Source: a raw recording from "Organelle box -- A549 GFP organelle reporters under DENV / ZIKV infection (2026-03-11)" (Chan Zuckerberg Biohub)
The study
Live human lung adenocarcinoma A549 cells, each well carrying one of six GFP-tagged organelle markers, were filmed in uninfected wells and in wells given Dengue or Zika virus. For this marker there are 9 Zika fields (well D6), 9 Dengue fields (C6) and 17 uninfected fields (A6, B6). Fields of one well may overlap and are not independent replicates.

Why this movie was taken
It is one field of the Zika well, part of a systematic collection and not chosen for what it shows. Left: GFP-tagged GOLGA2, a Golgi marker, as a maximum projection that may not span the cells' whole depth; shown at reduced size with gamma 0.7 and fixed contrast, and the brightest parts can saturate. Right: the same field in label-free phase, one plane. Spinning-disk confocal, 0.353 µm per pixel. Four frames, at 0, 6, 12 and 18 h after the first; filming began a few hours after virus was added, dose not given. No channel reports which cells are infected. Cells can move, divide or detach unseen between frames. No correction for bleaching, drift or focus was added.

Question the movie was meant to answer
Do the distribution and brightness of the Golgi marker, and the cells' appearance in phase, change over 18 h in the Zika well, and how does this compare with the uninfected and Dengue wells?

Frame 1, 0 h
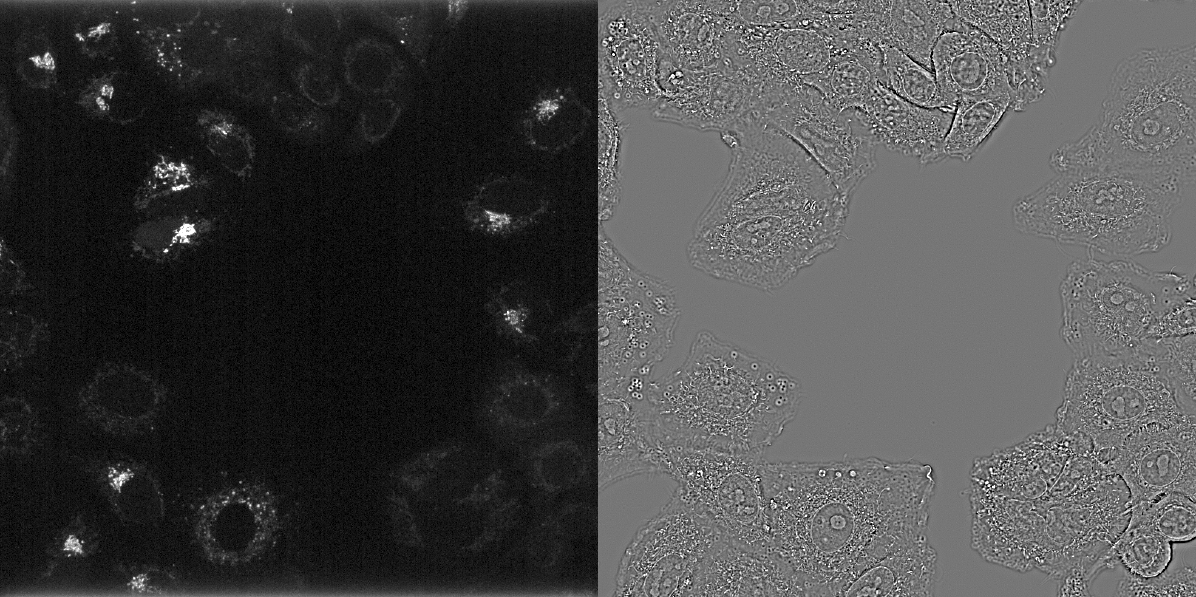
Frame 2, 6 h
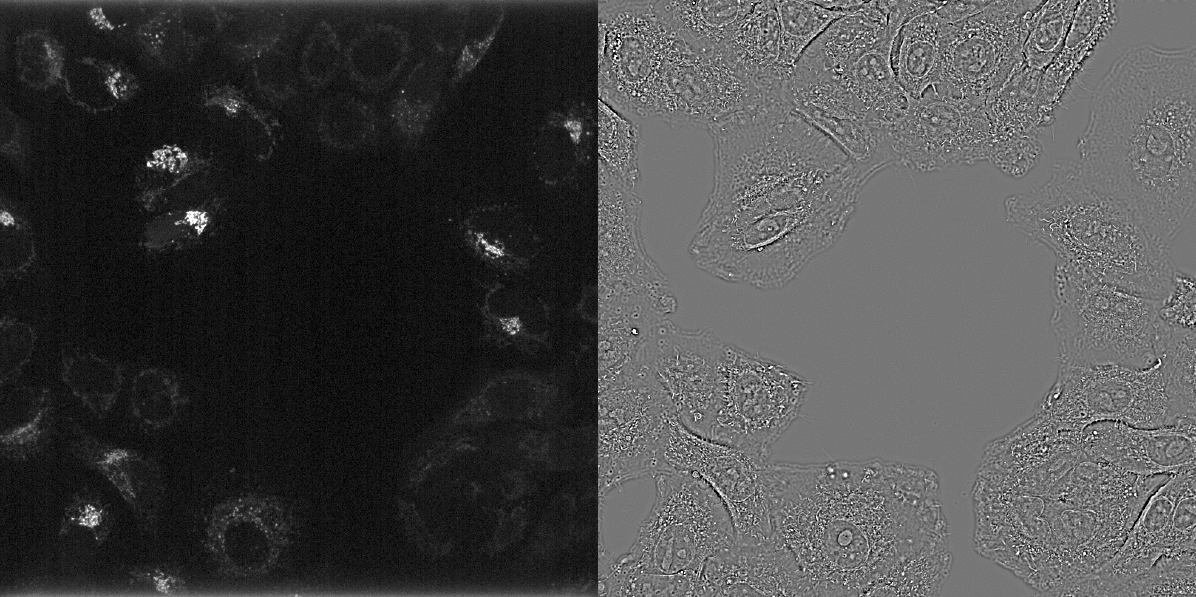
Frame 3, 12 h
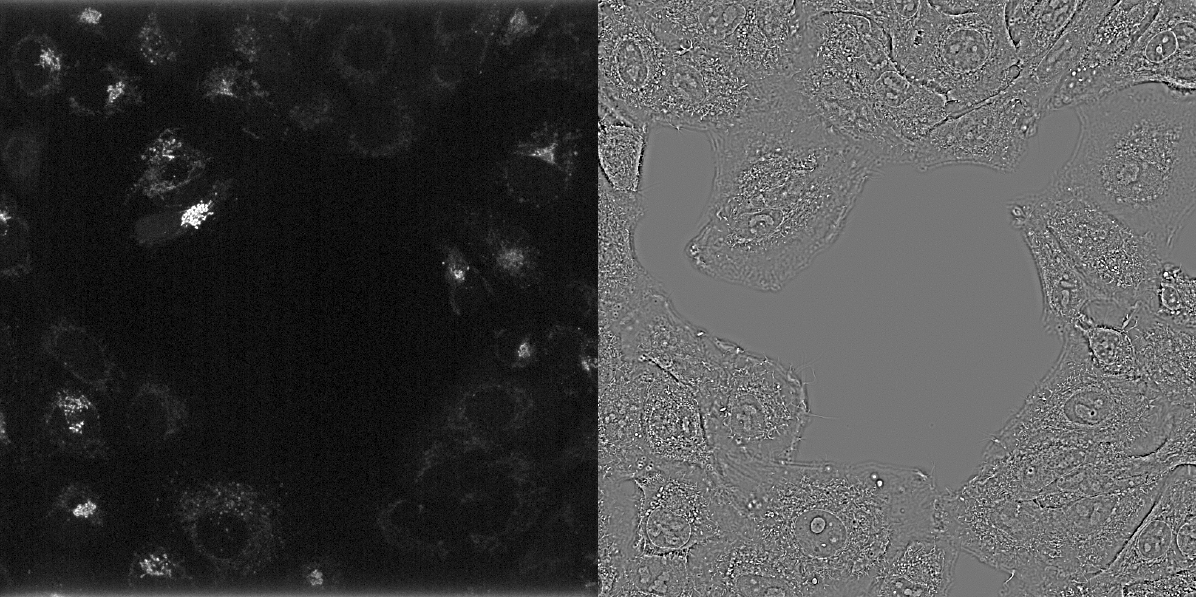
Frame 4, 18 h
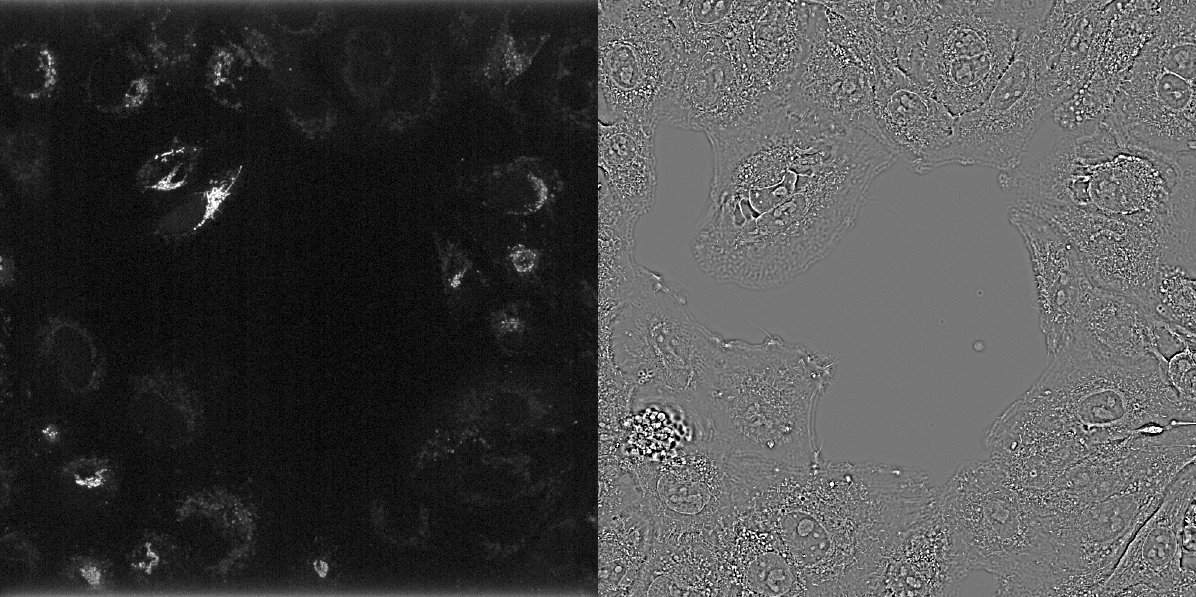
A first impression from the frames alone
One Golgi opens around a granular juxtanuclear zone before clear compartments appear, then partly regathers. Frames show: the GM130 mesh at 6 h becomes separate pieces capping and ringing a granular zone at 12 h, while the cell stays flat and the neighbouring Golgi stays dense and sharp. By 18 h the marker lies in bright bars, and large clear compartments appear in phase beside the nucleus. Established: GM130 helps link stacks into a ribbon that is normally gathered near the centrosome, and flavivirus-remodelled ER can accumulate beside the nucleus. Inference: a growing organelle mass (replication ER, endosomes or autophagosomes) displaces the stacks before any swelling is visible, so Golgi opening could be an early sign of the later vacuolation. Passing G2 unlinking is an alternative for the break-up but would not explain the compartments.

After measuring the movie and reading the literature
One Golgi breaks up around a granular mass
In one cell of a Zika-treated well, the Golgi scattered at 12 h around a granular mass beside the nucleus, then partly gathered into two bright bars at 18 h as clear pockets appeared, a layout already described in Zika-infected cells, although nothing here shows that this cell was infected.

Not testable here: whether this cell is infected, what the granular zone is, where the centrosome lies, and whether the cell is in G2. What follows is one cell, with cause untested.

Seen: the upper of two neighbouring cells has one Golgi body at 0 and 6 h (largest piece 0.84 and 0.83 of the bright area). At 12 h it is in 23 pieces (largest 0.25), with half the bright signal, and at 18 h it has partly regathered (0.64) into two bars. The Golgi just below stays mostly in one piece, so bleaching, focus and display scaling are unlikely causes. The maximum projection could mislead about whether pieces lie around or above the zone.

A granular zone beside the nucleus enlarges: 151, 279, 364 and 389 µm2. The region was hand-drawn and includes nuclear edges and late pocket outlines, so growth before 12 h is provisional. At 18 h the bars lie on its borders.

Two parts of the first reading fail. The largest 'clear compartment' holds a nucleolus-like body and is most likely the nucleus; only the flanking pockets look new. A curled outline is already at the left end at 12 h, so the order is not secure.

Does opening foretell vacuoles? Of 4 vacuolating or blistering cells followed by eye, 2 had a clearly opened Golgi one frame earlier and 2 had a compact main body. The latter two look looser at a lower threshold, so they weaken the rule without excluding it. A further cell lost its Golgi signal without vacuoles. Uninfected A6 cells also show rings around nuclei at 6 h, without vacuoles, as the published cell cycle predicts. Field-wide fragmentation did not separate Zika from control.

The best explanation, about 50%, is the known Zika replication compartment. In fixed SNB19 cells at 24 h, GM130-marked Golgi disperses onto the surface or core of the viroplasm in every cell with a mature one, and NS3 alone gives a similar structure. Live imaging shows ER clusters converging into perinuclear compartments, and Zika-induced vacuoles are published. The resemblance is inferred, since no viral or ER marker was filmed.

What remains new is the live order in one A549 cell, which 6 h sampling cannot establish. I score it as another likely case of a known rearrangement with a weak timing claim. Imaging ER, centrosome and GM130 every 10-15 min, then staining the same cells for viral protein, would decide it.

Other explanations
1. Cell-cycle (S/G2) opening, about 25% for the break-up. For: uninfected A6 cells ring the nucleus at 6 h, and Golgi in that area are compact later without vacuoles; published in RPE1 cells. Against: here the pieces surround a cytoplasmic zone, and the pockets are unexplained. Not testable without a cycle marker.
2. Stress or dying cell (autophagy, lysosomes, osmotic swelling) without virus-specific organisation, about 20%. For: high-texture or rounded cells occur in all wells. Against: the Golgi partly regathers and the cell stays flat.
3. Projection, focus or overlapping cells, about 5%. The maximum projection cannot say whether pieces lie around, above or below the zone, phase is one plane, and an apparent ring or bar could be a projected sheet. It is unlikely to make 1 piece into 23 in one cell while its neighbour stays intact.

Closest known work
Nearest: PMC8699624 (passages opened). In Zika-infected SNB19 cells at 24 h, GM130-marked Golgi changes from one contiguous unit to a dispersed structure on the surface and/or core of a perinuclear viroplasm, in 100% of cells with mature viroplasms. Same: marker, virus, layout. Differs: fixed cells, another cell line, viroplasm stained; no vacuole sequence in the passages read. Left as new: only the live order in one A549 cell.
PMC13517270 (passages opened): repeats this; NS3 alone gives a similar structure with Golgi at its surface. Fixed cells.
PMC10754076 (passages opened): live imaging of ER clusters converging into perinuclear compartments of 50-300 µm2. No Golgi timing in the passages read.
PMC8648732 (passages opened): GM130 expansion/fragmentation in Dengue and Zika infection at 48 h, fixed.
PMC9555206 (passages opened): Zika-induced vacuoles and paraptosis-like death.
PMC7290758 (passages opened): Golgi opening with the cell cycle, the main rival.
PMC8435300 (abstract only): Golgi barely visible in Zika-infected glioblastoma cells.
No paper found following one live cell from Golgi opening to vacuolation in Zika infection.

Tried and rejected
Field-wide Golgi fragmentation, share of Golgis with largest piece <0.5 at 18 h: Zika 0.06, 0.36, 0.10; Dengue 0.07; uninfected 0.00, 0.09. The same measure finds the target (0.27, 20 pieces at 12 h) but also dim cells near threshold, and strongly fragmented objects in an uninfected field at 0 and 18 h. No clean Zika effect: a result against a virus-wide reading.
High-texture phase area, 0 to 18 h: Zika 0.6 to 2.7, 3.1 to 7.2, 4.6 to 6.9% of cell area; Dengue 2.1 to 3.3%; uninfected 2.6 to 0.7 and 3.7 to 2.6%. Consistent with damage in the virus wells, but few wells and not specific; the main field's starting value is lower than the controls'.
The idea that all clear spaces at 18 h are vacuoles was rejected. A second granular-zone measure excluding nuclear edges was not made.

